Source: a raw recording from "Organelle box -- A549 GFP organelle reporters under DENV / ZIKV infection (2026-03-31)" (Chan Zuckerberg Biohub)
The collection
Live A549 human lung adenocarcinoma cells, each well carrying one GFP-tagged organelle marker, were filmed every 6 h on a spinning-disk confocal as two uninfected control wells, a dengue-virus well and a Zika-virus well, so that organelles and cell shape can be compared across conditions. With this marker there are 9 dengue fields (well C5), 9 Zika fields (D5) and 18 uninfected fields (A5, B5). Fields of one well may overlap and are not independent replicates.

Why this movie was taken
It is one dengue field from well C5, not chosen for what it shows. Left: GFP-tagged CLTA, a marker for clathrin-coated vesicles (maximum projection that may not span the whole cell depth; gamma 0.7, fixed contrast, brightest parts can saturate). Right: label-free phase, one plane. Four frames, at 0, 6, 12 and 18 h after the first; filming began a few hours after virus was added, dose not given. Scale 0.352 µm per pixel. No channel reports which cells are infected, and cells can move, divide or detach unseen between frames. Bleaching, drift and focus are uncorrected.

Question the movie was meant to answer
In a well given dengue virus, do the distribution or brightness of the clathrin marker, or the cells' shape and number, change over 18 h, and does any change differ from uninfected wells?

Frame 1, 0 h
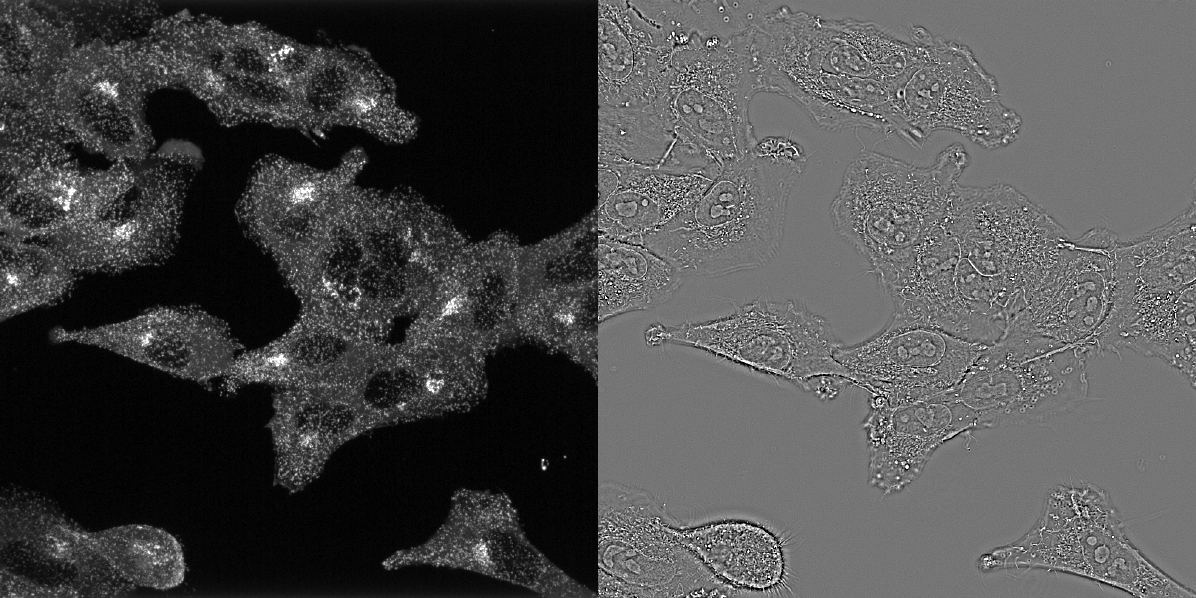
These A549 lung epithelial cells are running ordinary clathrin traffic, with no obvious damage in the first frame. Clathrin light chain A binds the heavy chains of three-legged triskelia, which assemble into coats that bend membrane into vesicles and are then stripped off and reused. The tagged CLTA shows the pools expected from other work: fine puncta across each cell out to its margins, probably plasma-membrane pits mixed with coated vesicles and endosomes; a bright cluster beside most nuclei, probably trans-Golgi and recycling-endosome coats; and a diffuse haze, presumably unassembled cytosolic protein. Nuclei are dim, and the puncta over them probably lie above or below in the projection.

Most cells are flat and joined in islands, with clear nuclei and nucleoli in phase. One thick, rounded cell bristles with retraction fibres, and a smooth bulge on another cell's edge holds haze but few puncta; either could be normal shape change.

In other cells dengue commonly enters by clathrin-mediated endocytosis, replicates on ER membranes and leaves through the Golgi. The experiment therefore asks whether infection alters clathrin sorting or cell survival. Filming began after virus addition, so this is not a pre-infection baseline, and nothing here identifies infected cells.

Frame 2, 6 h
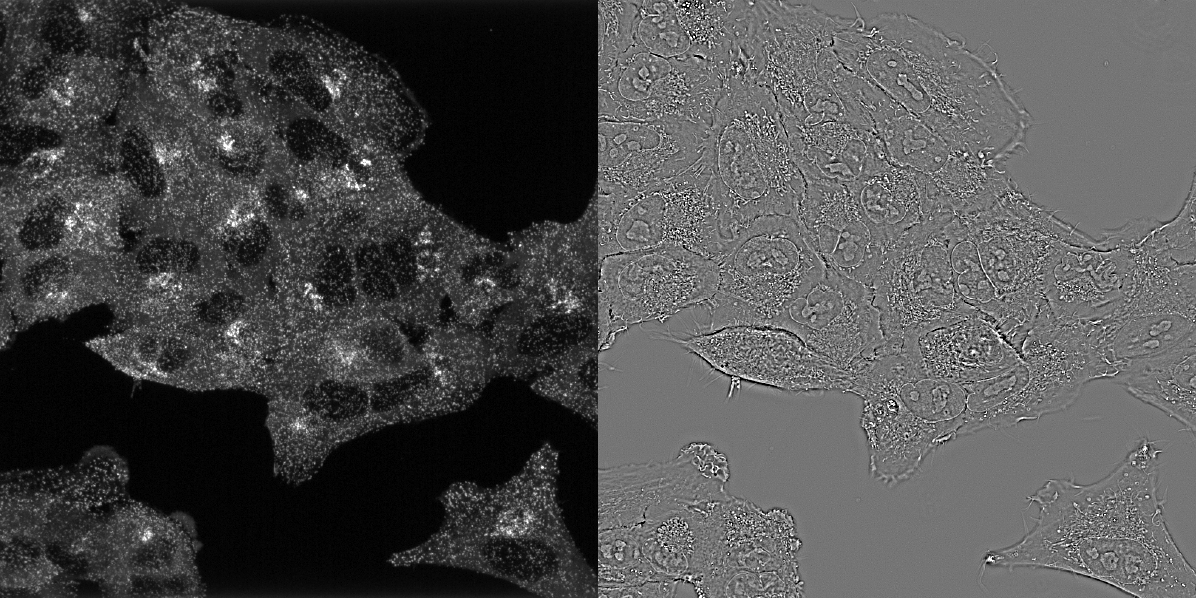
The upper-left, upper and central islands have merged into one sheet with only small holes left, while the lower-left island and a spread cell at lower right still stand apart across wide open gaps. Lamellipodia probably drove the merger: protruding edges crawl over free substrate until they meet neighbours and junctions form. A broad, thin lamella still faces open space at the sheet's upper edge. Cells now cover about 63% of the field, up from 49%, and more nuclei occupy the former gap, so cells moved in or divided; no mitotic figure is evident. Three uninfected fields gained 5 to 11 points in the same interval, so this spreading is brisk but not arrested.

Clathrin organization survived the rearrangement. CLTA still marks puncta throughout the cells and clusters beside most nuclei. The brightest clusters are about 18% dimmer than at 0 h, against 10 to 14% in the uninfected fields, a difference too small to read as viral.

The original smooth bulge is gone, but two similar haze-filled bulges now sit on the lower-left island, where the bristling round cell is no longer recognizable. A formerly flat cell at the sheet's lower edge has thickened instead. Bulging and rounding therefore look transient, and nothing shows widespread loss of attachment.

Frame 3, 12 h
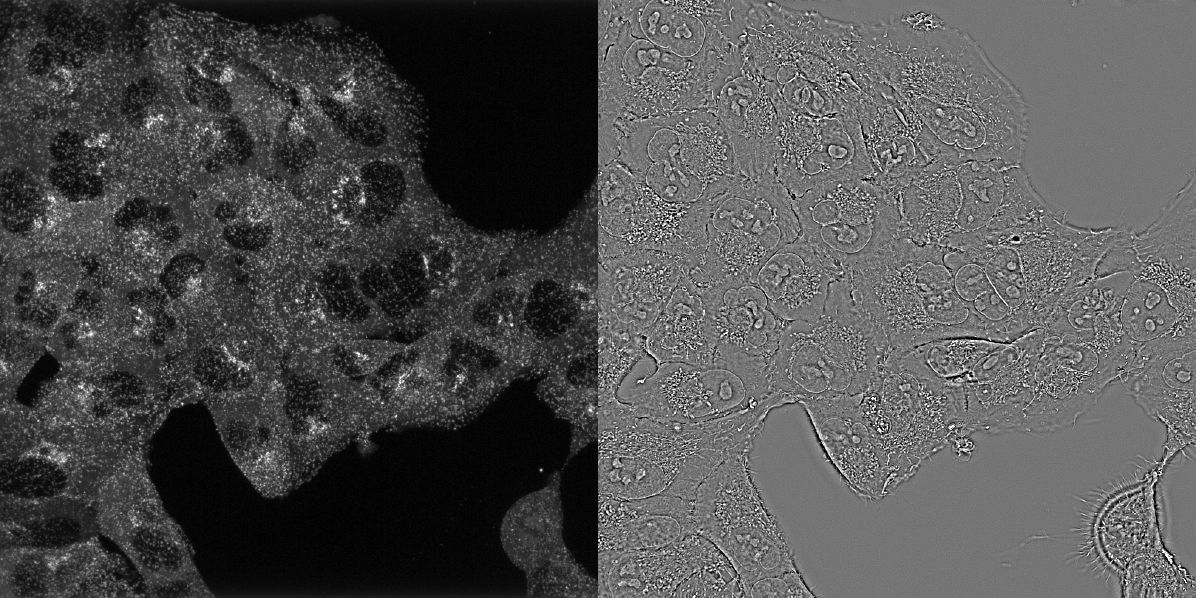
The lower-left island has now joined the main sheet, probably by lamellipodial crawling: flattened cells fill much of the open substrate between them, leaving a small pocket and a concave bay. Cells cover about 69% of the field, up from 63%, a gain like that of uninfected fields (6 to 8 points). More nuclei occupy the joined region, through migration, division or both. On the right, a narrow cleft lies beside a thickened cell inside the sheet.

CLTA still marks puncta throughout the sheet, so clathrin coats persist. The juxtanuclear clusters have dimmed: the brightest are about 34% below 0 h, against 14 to 19% in three uninfected fields, although average CLTA signal over the cells fell by about 10% in this field and 10 to 13% in those. General bleaching therefore does not easily explain the extra loss. Fewer coats at the trans-Golgi and recycling endosomes, looser clusters in flatter cells, or a focus difference could; a viral effect on sorting remains a guess.

The lone spread cell can no longer be identified. Near its former place, a thick cell bristling with fibres carries haze and only faint puncta, and thin tracks mark nearby bare substrate. It may be that cell, retracted. Most cells remain attached and flat, so no widespread cytopathic effect is visible.

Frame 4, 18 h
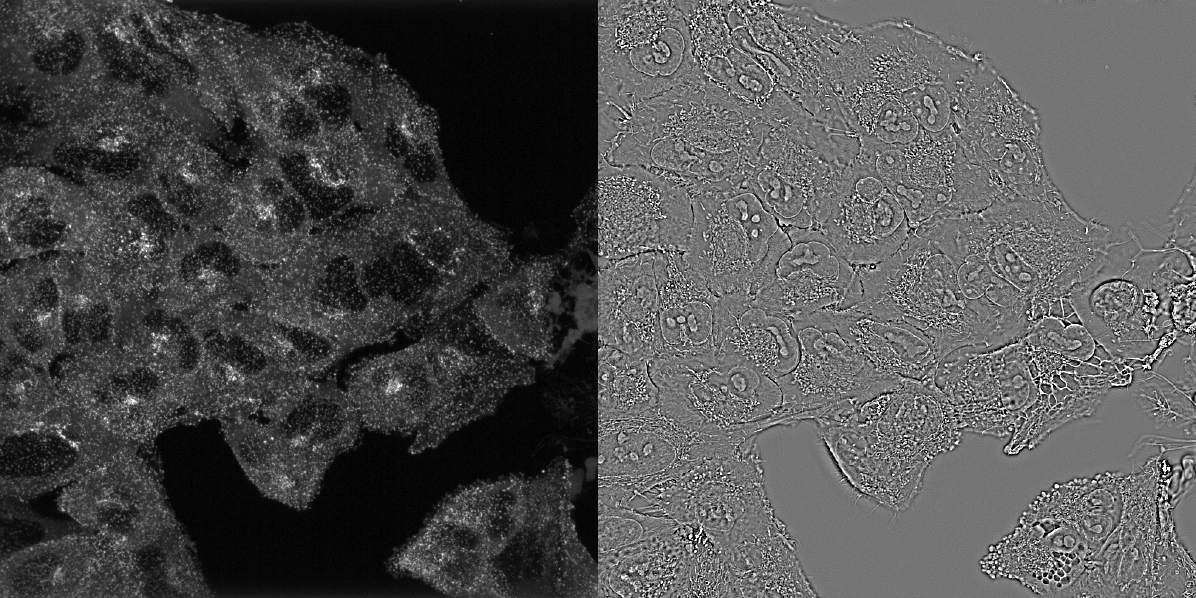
The sheet is breaking down locally at its right edge, where cells had been joined at 12 h. At least one cell there has probably died: its remains are ragged in phase and hold smooth CLTA haze with almost no puncta, as expected if coats no longer assemble. Faint branching residue marks substrate those cells covered, probably membrane left by retraction. The narrow cleft beside the thick cell has widened into an open slit, so tension or lost adhesion may be pulling neighbours apart. Uninfected fields also show gaps, blebbing cells and occasional dead-looking cells, so these alone do not indicate infection.

A cell next to the damage, and one in the lower-right group, contain clustered large vacuoles in phase yet keep abundant CLTA puncta, so they are probably stressed but retain clathrin-coated structures. Another dengue field has a similar cell at 18 h; no comparable cell was seen in the late frames of three uninfected fields. The vacuoles may be swollen endosomes, macropinosomes or ER, and dengue is a possible cause.

The lower-right group is spread but blebbing at its margin, with several nuclei and clear puncta, so the bristling cell may have respread and others moved in or divided. Elsewhere the sheet stays attached and the left pocket has nearly closed. Juxtanuclear clusters persist, the brightest about 37% below 0 h, against 18 to 19% in uninfected fields.

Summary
CLTA, the light chain of clathrin triskelia, marks coats forming and being recycled at three places: scattered puncta (probably membrane pits, vesicles and endosomes), juxtanuclear clusters (probably trans-Golgi and recycling-endosome coats) and cytosolic haze (probably unassembled clathrin). At 0 h, A549 cells formed separate islands with fine puncta and compact, bright clusters. By 6 h the upper and central islands had merged, probably by lamellipodial crawling, with migration or division adding nuclei; by 12 h the lower-left island had joined. Cell cover rose from 49% to 72% of the field over 18 h. Puncta persisted throughout, but the brightest clusters dimmed steadily. By 18 h a small pocket on the left had nearly closed, but the sheet failed locally on the right: at least one cell had probably died, a cleft already present at 12 h opened into a slit, and two cells or more carried large vacuoles. Most cells remained attached. The system mainly showed sheet growth, with focal damage late.

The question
Partly answered. Cell arrangement changed, but growth resembled the controls: cover rose 23 points here and 21 to 26 in three uninfected fields from two wells. Mean CLTA signal over cells fell about 15%, against 14 to 16%, so overall brightness does not separate them. The juxtanuclear clusters may: the brightest fell about 37% by 18 h here and 34 to 38% in two other dengue fields, against 18 to 19% in the uninfected fields. All three dengue fields come from one well, may overlap, and could differ in focus or cell shape, so this is a lead and not proof. Clipping of the brightest pixels, commonest at 0 h, would make the true falls larger. Gaps, blebbing and dead-looking cells also occur uninfected; clustered large vacuoles were seen in two of three dengue fields and in none of the three uninfected ones, too few cells to count as a rate. Infected cells are unmarked and filming began after virus addition, so dengue cannot be named as the cause.

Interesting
1. Vacuolated cells at 18 h still carry abundant CLTA puncta. The vacuoles could be swollen endosomes, macropinosomes or dilated ER, from infection or from stress near a dying cell. Their presence is fairly certain, their cause unknown. Test with dextran uptake, LAMP1 and ER markers plus viral NS3 or dsRNA staining, counted across all fields.
2. Juxtanuclear clusters dim about twice as much in the dengue fields as in uninfected ones while mean signal falls equally. Clathrin may leave the trans-Golgi and recycling endosomes, or those organelles may disperse; a well-to-well difference is also possible. Confidence is low to moderate. Test with TGN46 and AP-1 staining beside dsRNA, in replicate wells.
3. Closely packed groups of two or three nuclei persist in the central sheet from 0 to 18 h. They could be multinucleate cells from failed cytokinesis or fusion, or crowded neighbours. Paired and lobed nuclei also appear in uninfected wells, so infection need not be involved. Test with membrane and DNA labels at intervals of minutes.

